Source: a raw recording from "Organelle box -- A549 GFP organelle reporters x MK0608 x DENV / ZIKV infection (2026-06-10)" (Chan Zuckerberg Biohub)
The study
Live A549 human lung adenocarcinoma cells carry one GFP organelle marker and one mCherry virus reporter. Wells are uninfected or infected with the virus matching the reporter (dengue or Zika), with MK-0608, an inhibitor of viral genome replication, or its solvent DMSO.

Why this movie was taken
It is one of 16 fields of the Zika-infected, DMSO vehicle condition. It can be compared with uninfected and MK-0608 (30 uM) wells; fields of one well may overlap and are not independent replicates. Top left: GFP-G3BP1, a stress granule marker (maximum projection, perhaps not the full cell depth). Top right: label-free phase, one plane. Bottom left: mCherry pAL17, a Zika translocation sensor; from general knowledge, such sensors are anchored in the endoplasmic reticulum and designed to enter the nucleus when cut by viral protease. Bottom right: merge, GFP green, mCherry magenta. Spinning-disk confocal, 0.352 µm per pixel. Four frames, at 0, 6, 12 and 18 h after the first; filming began a few hours after virus addition, exact time and dose not given. Cells can move, divide or detach unseen between frames. Contrast is fixed, gamma 0.7; bright parts can saturate; no bleaching, drift or focus correction.

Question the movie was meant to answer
Do the distributions of G3BP1 and the Zika sensor, and the cells' appearance, change over 18 h in this Zika-exposed, vehicle-treated well, and if so when and in which cells?

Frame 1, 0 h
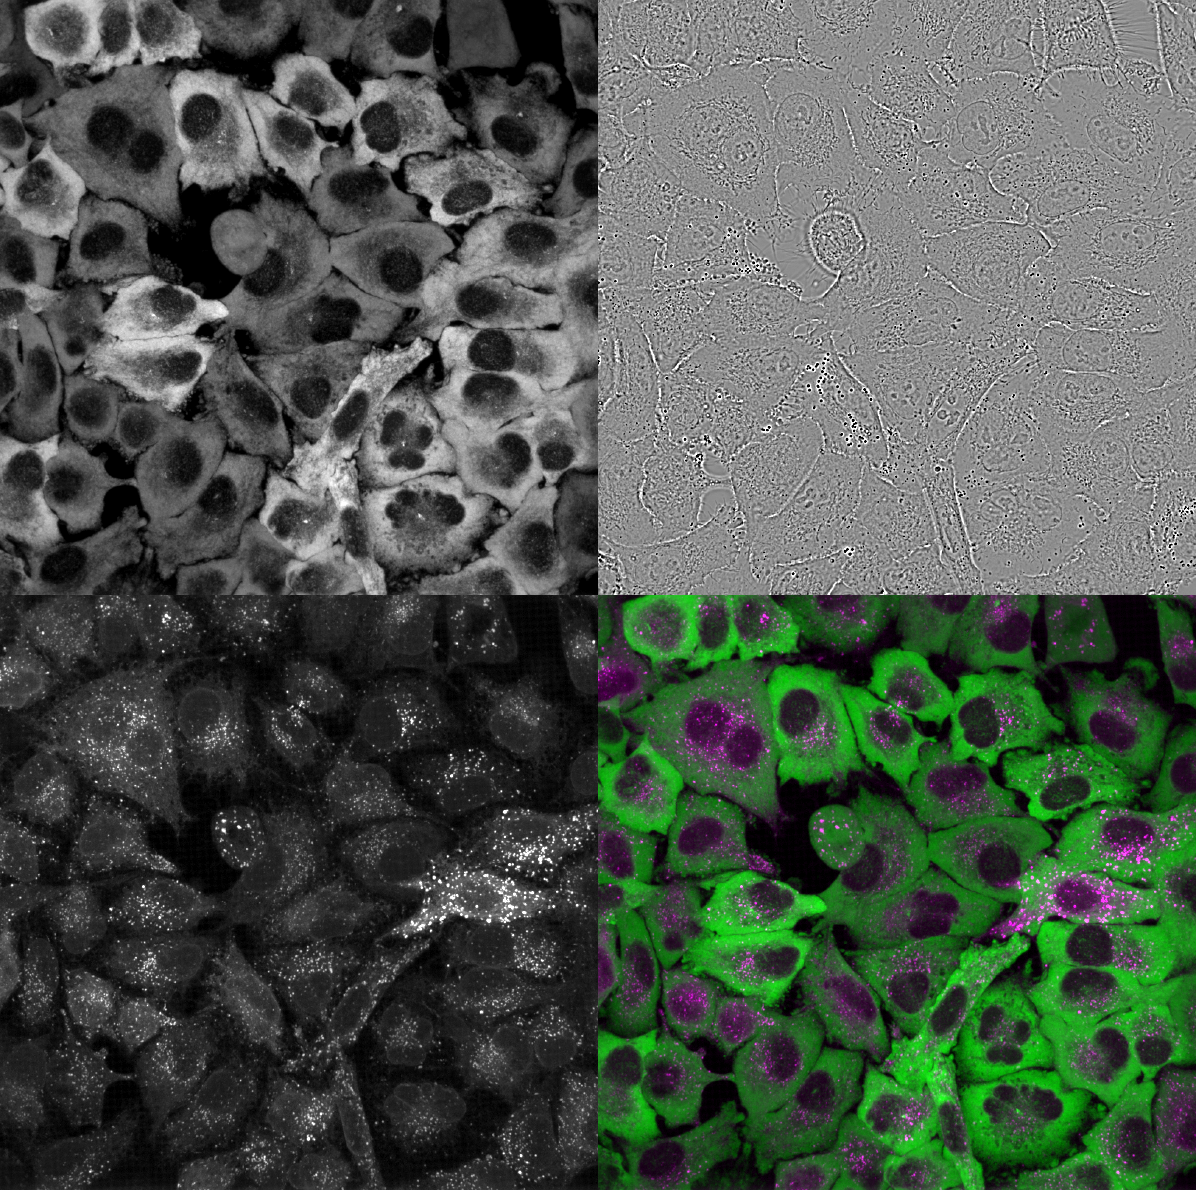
These A549 cells form a nearly confluent epithelial sheet, carrying one reporter for the host stress response and one for the virus. G3BP1 is an RNA-binding protein, normally dispersed in the cytoplasm; when translation initiation stalls, mRNA released from ribosomes drives its condensation into stress granules. Zika translates its polyprotein at the ER, where NS2B-NS3 protease cleaves it. If the sensor works as designed, that protease also frees mCherry to enter the nucleus. In other work, flaviviruses often suppress stress granules, so their absence would not rule out infection.

At this point the cells look largely unstressed: G3BP1 fills the cytoplasm smoothly and is excluded from nuclei, at levels that vary between cells. The few compact spots, such as those beside lobed nuclei, are too sparse to indicate a general granule response. The sensor sits in a faint cytoplasmic haze, some nuclear rims and many puncta, possibly aggregates or lysosomes, with no clear nuclear filling; nuclei look tinted in the merge partly because G3BP1 is missing there. One rounded cell with retraction fibres and no G3BP1-free nucleus is probably mitotic, though it could be detaching. The multilobed and multinucleate cells cannot be attributed to Zika from one frame. Protease activity is therefore not yet evident, which fits early infection or uninfected cells.

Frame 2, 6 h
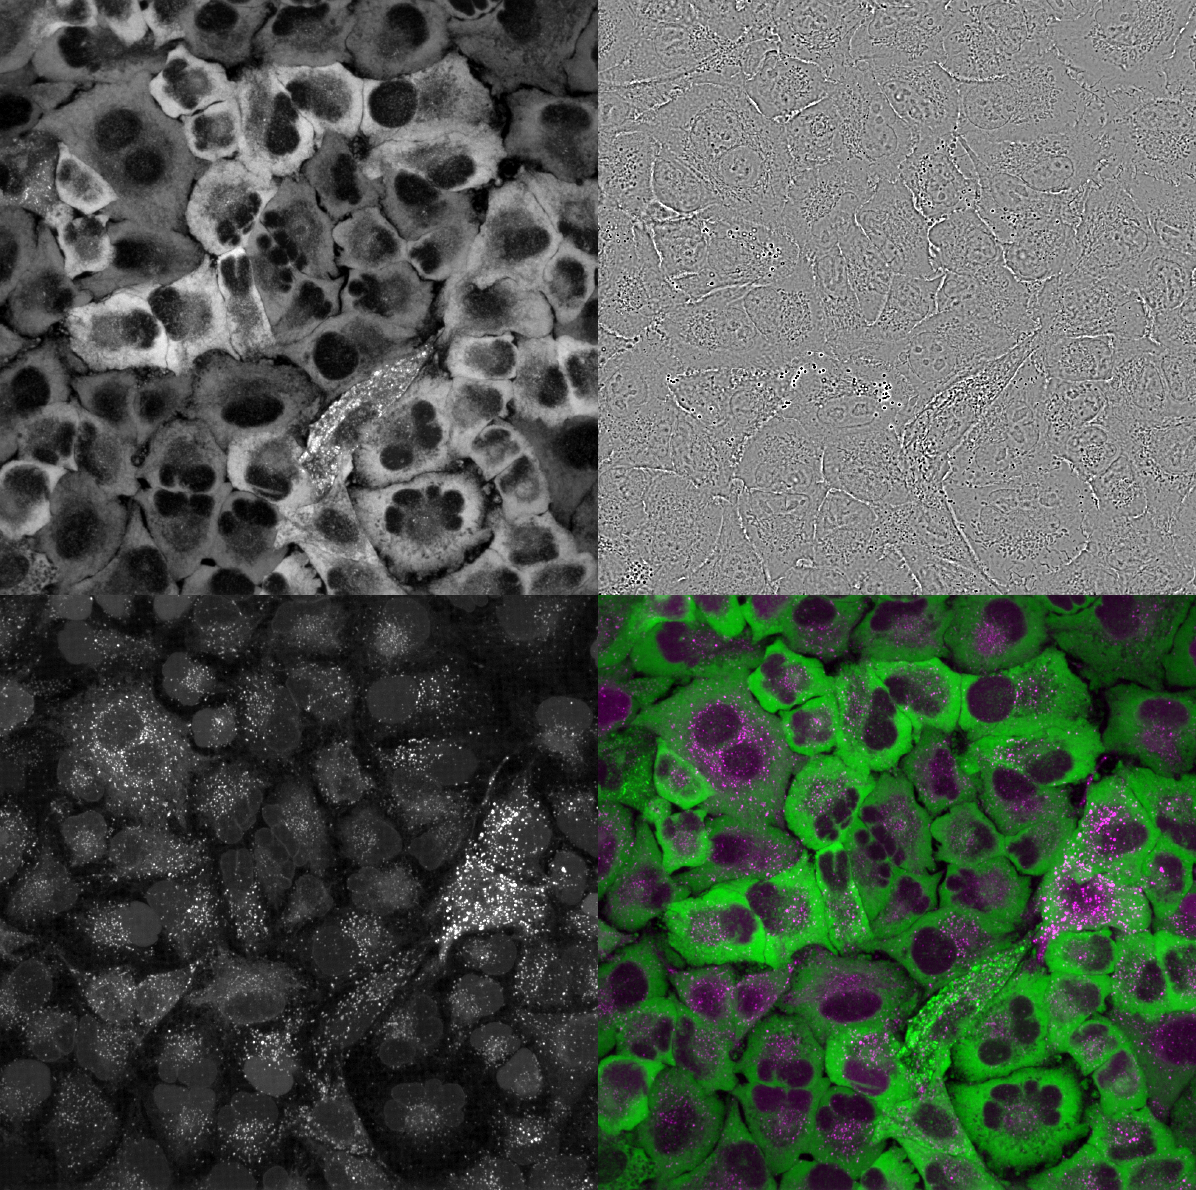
Some cells now appear to release the sensor: mCherry fills several nuclei above the cytoplasmic level, where at 0 h it outlined rims or marked puncta. The share of measured nuclei at more than 1.5 times their surroundings roughly doubles, from about 20% to 44%, while uninfected wells stay near 13%. That fits NS2B-NS3 cutting the ER-anchored reporter rather than background release. Neighbours still have dark nuclei, so the response is uneven, probably reflecting different infection times or sensor levels.

More nuclei are now kidney-shaped or lobed, many curved around a rounded juxtanuclear zone with less G3BP1 than the outer cytoplasm. Uninfected cells also have lobed nuclei cupping such zones, so the zone may simply be the crowded centrosome and Golgi region. In other work, Zika remodels ER into replication compartments beside the nucleus (PMC13517270), which could enlarge it, but nothing here marks those membranes. Crowding or abnormal division could also contribute.

G3BP1 stays smooth in most cells, including those with filled nuclei. One spindle-shaped cell, probably the bright elongated one from 0 h, is now packed with puncta, and one cell at the field edge has finer ones, which suggests stress granules or aggregates. The spindle cell's nucleus shows no clear sensor filling, so its response is not obviously virus-driven. The gap beside the rounded cell has closed, but that cell's fate was unseen.

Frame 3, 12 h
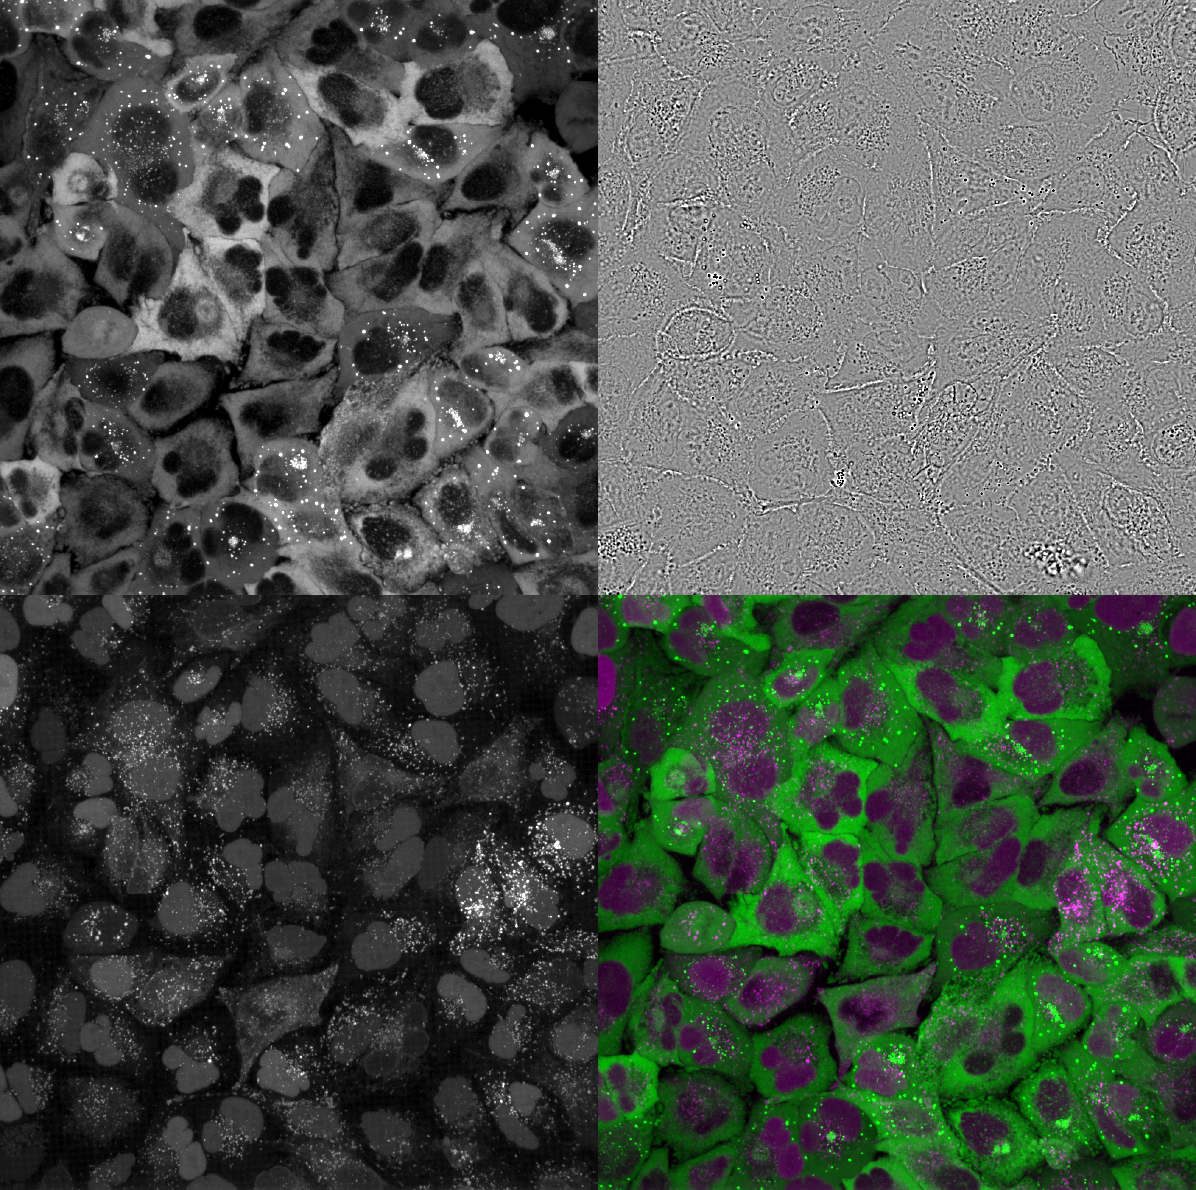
The sheet has moved from sensor release into a G3BP1 condensation response. Most nuclei now hold mCherry above their cytoplasm while the cytoplasmic haze fades, as expected if the sensor is leaving the ER; uninfected wells show no comparable shift, so cleavage has probably spread. G3BP1 has gathered into compact foci in a large minority of cells, some scattered toward the edge and others clustered beside the nucleus, and foci across the field nearly triple from 6 h. They coincide with sensor puncta no more than chance predicts, which argues against bleed-through.

Many granule-bearing cells have filled nuclei, but many other filled nuclei sit in smooth G3BP1 cytoplasm, so condensation appears to lag behind cleavage and to vary between cells. Viral double-stranded RNA is the probable trigger. In other work, A549 cells with intact RNase L answer double-stranded RNA with small RNase L-dependent G3BP1 bodies rather than PKR-driven stress granules (PMC7008361, PMC10830107), so the small round foci may be those bodies. The juxtanuclear clusters may instead reflect recruitment near replication sites.

The spindle cell is probably the mottled one now pressed against its multilobed neighbour. Its bright puncta have gone and its nucleus now holds sensor, so its condensation was transient and preceded visible release. Two rounded cells have G3BP1 throughout; one, at the field edge, shows a G3BP1-poor band like a metaphase plate and the other a fainter one, so division apparently continues.

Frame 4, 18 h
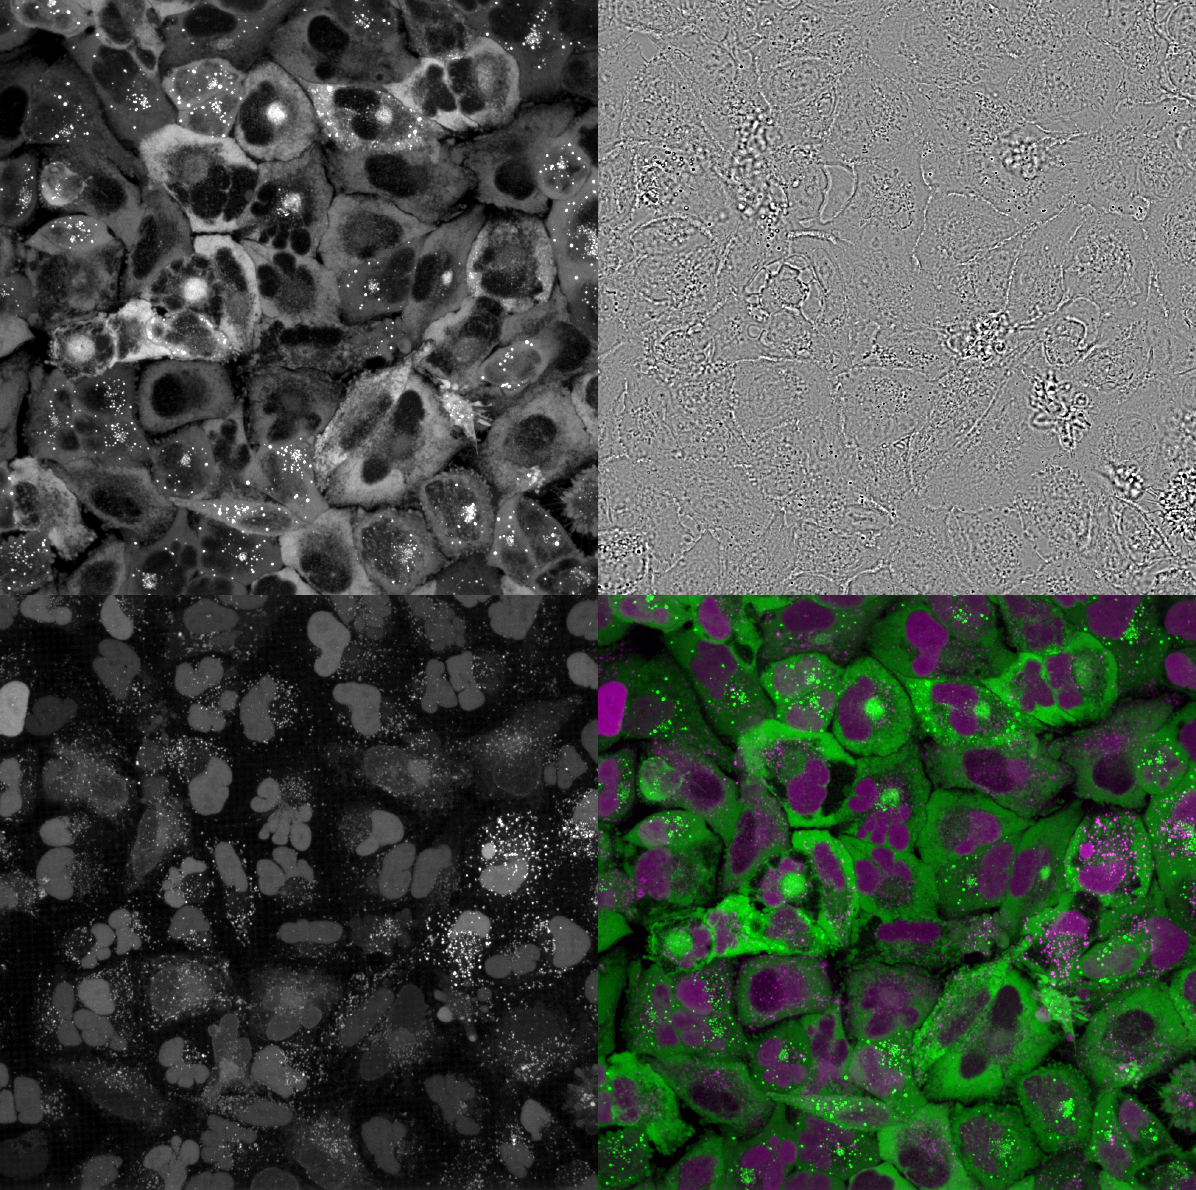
The infection response appears to be entering a late, damaging phase. In several cells, G3BP1 now forms one juxtanuclear mass, about 5-8 µm across in the largest, that the nucleus curves around, in the position of the earlier pale zone. One bright cell, probably the one with a faint ring there at 12 h, also has G3BP1-free holes around its mass, some without mCherry and so probably vacuoles rather than nuclear lobes. In other work, G3BP1 colocalizes with Zika double-stranded RNA and sediments with replication complexes (PMC6613768), and Zika replication vesicles in A549 cells cluster in an aggresome-like body at the microtubule-organizing centre (PMC13288479). The masses could therefore be both, though nothing here marks viral RNA.

Scattered foci persist elsewhere, without becoming universal. Sensor-filled nuclei are widespread, often lobed, and stand out further as the cytoplasm dims. The multilobed cell and its spindle-like neighbour still have smooth G3BP1, yet their nuclei hold sensor well above the cytoplasm, so cleavage need not bring condensation. A few other cells keep the sensor as haze and nuclear rims, with mostly smooth G3BP1, perhaps because they are uninfected or infected late.

Phase shows more blebbed clusters than at 12 h. One matches a shrunken, spiky G3BP1-bearing remnant with several small, rounded sensor-bright bodies, which look like nuclear fragments or blebs and suggest death of a cell that had released its sensor. No such clusters stand out in the uninfected fields compared, so death probably follows infection.

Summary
Zika translates its polyprotein at the ER, where NS2B-NS3 protease should cut the sensor and free mCherry to enter the nucleus. Host cells can sense viral RNA and stall translation or activate RNase L, either of which can gather G3BP1 into granules.

At 0 h the A549 sheet looked mostly unstressed, with smooth cytoplasmic G3BP1 and sensor in haze, nuclear rims and puncta. By 6 h several nuclei had filled with mCherry, and more were lobed or curved around a G3BP1-poor juxtanuclear zone, an arrangement uninfected cells also show. G3BP1 stayed smooth in most of these cells. By 12 h most nuclei were filled, and a large minority of cells had G3BP1 foci. By 18 h nuclei stood out further as the cytoplasm dimmed, scattered foci persisted, and several cells held one juxtanuclear G3BP1 mass, up to about 8 µm across. Blebbed clusters in phase suggest that some cells were dying. Sensor release therefore appeared before widespread G3BP1 condensation, though cell-to-cell timing varied.

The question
Yes, all three readouts change. Nuclei with sensor above 1.5 times their surroundings rise from about 20% at 0 h to 44%, 58% and 65% at 6, 12 and 18 h. G3BP1 foci nearly triple between 6 and 12 h, and large masses are clear at 18 h. Nuclear lobing increases modestly, and blebbed clusters are most evident at 18 h. Responses are uneven: some filled nuclei keep smooth G3BP1, and a few cells keep unfilled nuclei to the end. Six-hour gaps prevent exact onset times and reliable tracking of most cells.

In the uninfected fields compared, vehicle or MK-0608, nuclear sensor, G3BP1 foci and masses show no such rise, so the changes go with infection. In two infected MK-0608 fields the same responses come later and weaker: nuclei fill mainly at 12-18 h, foci rise only at 18 h, and no comparable large masses are seen. Replication therefore probably drives the pace, though the drug did not abolish release. These are a few fields from single wells.

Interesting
1. Many sensor-filled nuclei coexist with smooth G3BP1, at 6 h especially. The virus may delay or suppress condensation, or sensing may simply lag behind protease activity. The lag is moderately certain; its cause is not. Frequent imaging with single-cell tracking, and PKR- or RNase L-knockout cells, would test this.

2. G3BP1 masses sit where nuclei curve inward, in the position of earlier pale zones. Pale zones also occur uninfected, but the masses do not appear in the control fields viewed. They could mark recruitment to replication sites, an aggresome-like deposit, or both, since Zika replication vesicles in A549 cells can cluster in aggresome-like bodies (PMC13288479). The position is fairly certain, the identity uncertain. Staining for double-stranded RNA, NS3, eIF3, vimentin and γ-tubulin would help, as would cycloheximide, which dissolves canonical stress granules.

3. One spindle-shaped cell was packed with G3BP1 puncta at 6 h without clear nuclear sensor. What is probably the same cell had lost the puncta by 12 h and held sensor in its nucleus at 12 and 18 h. It may have made an early transient stress response that infection later suppressed, or the puncta may have been unrelated. Confidence is low, from one cell. Viral antigen staining and frequent imaging would distinguish these.

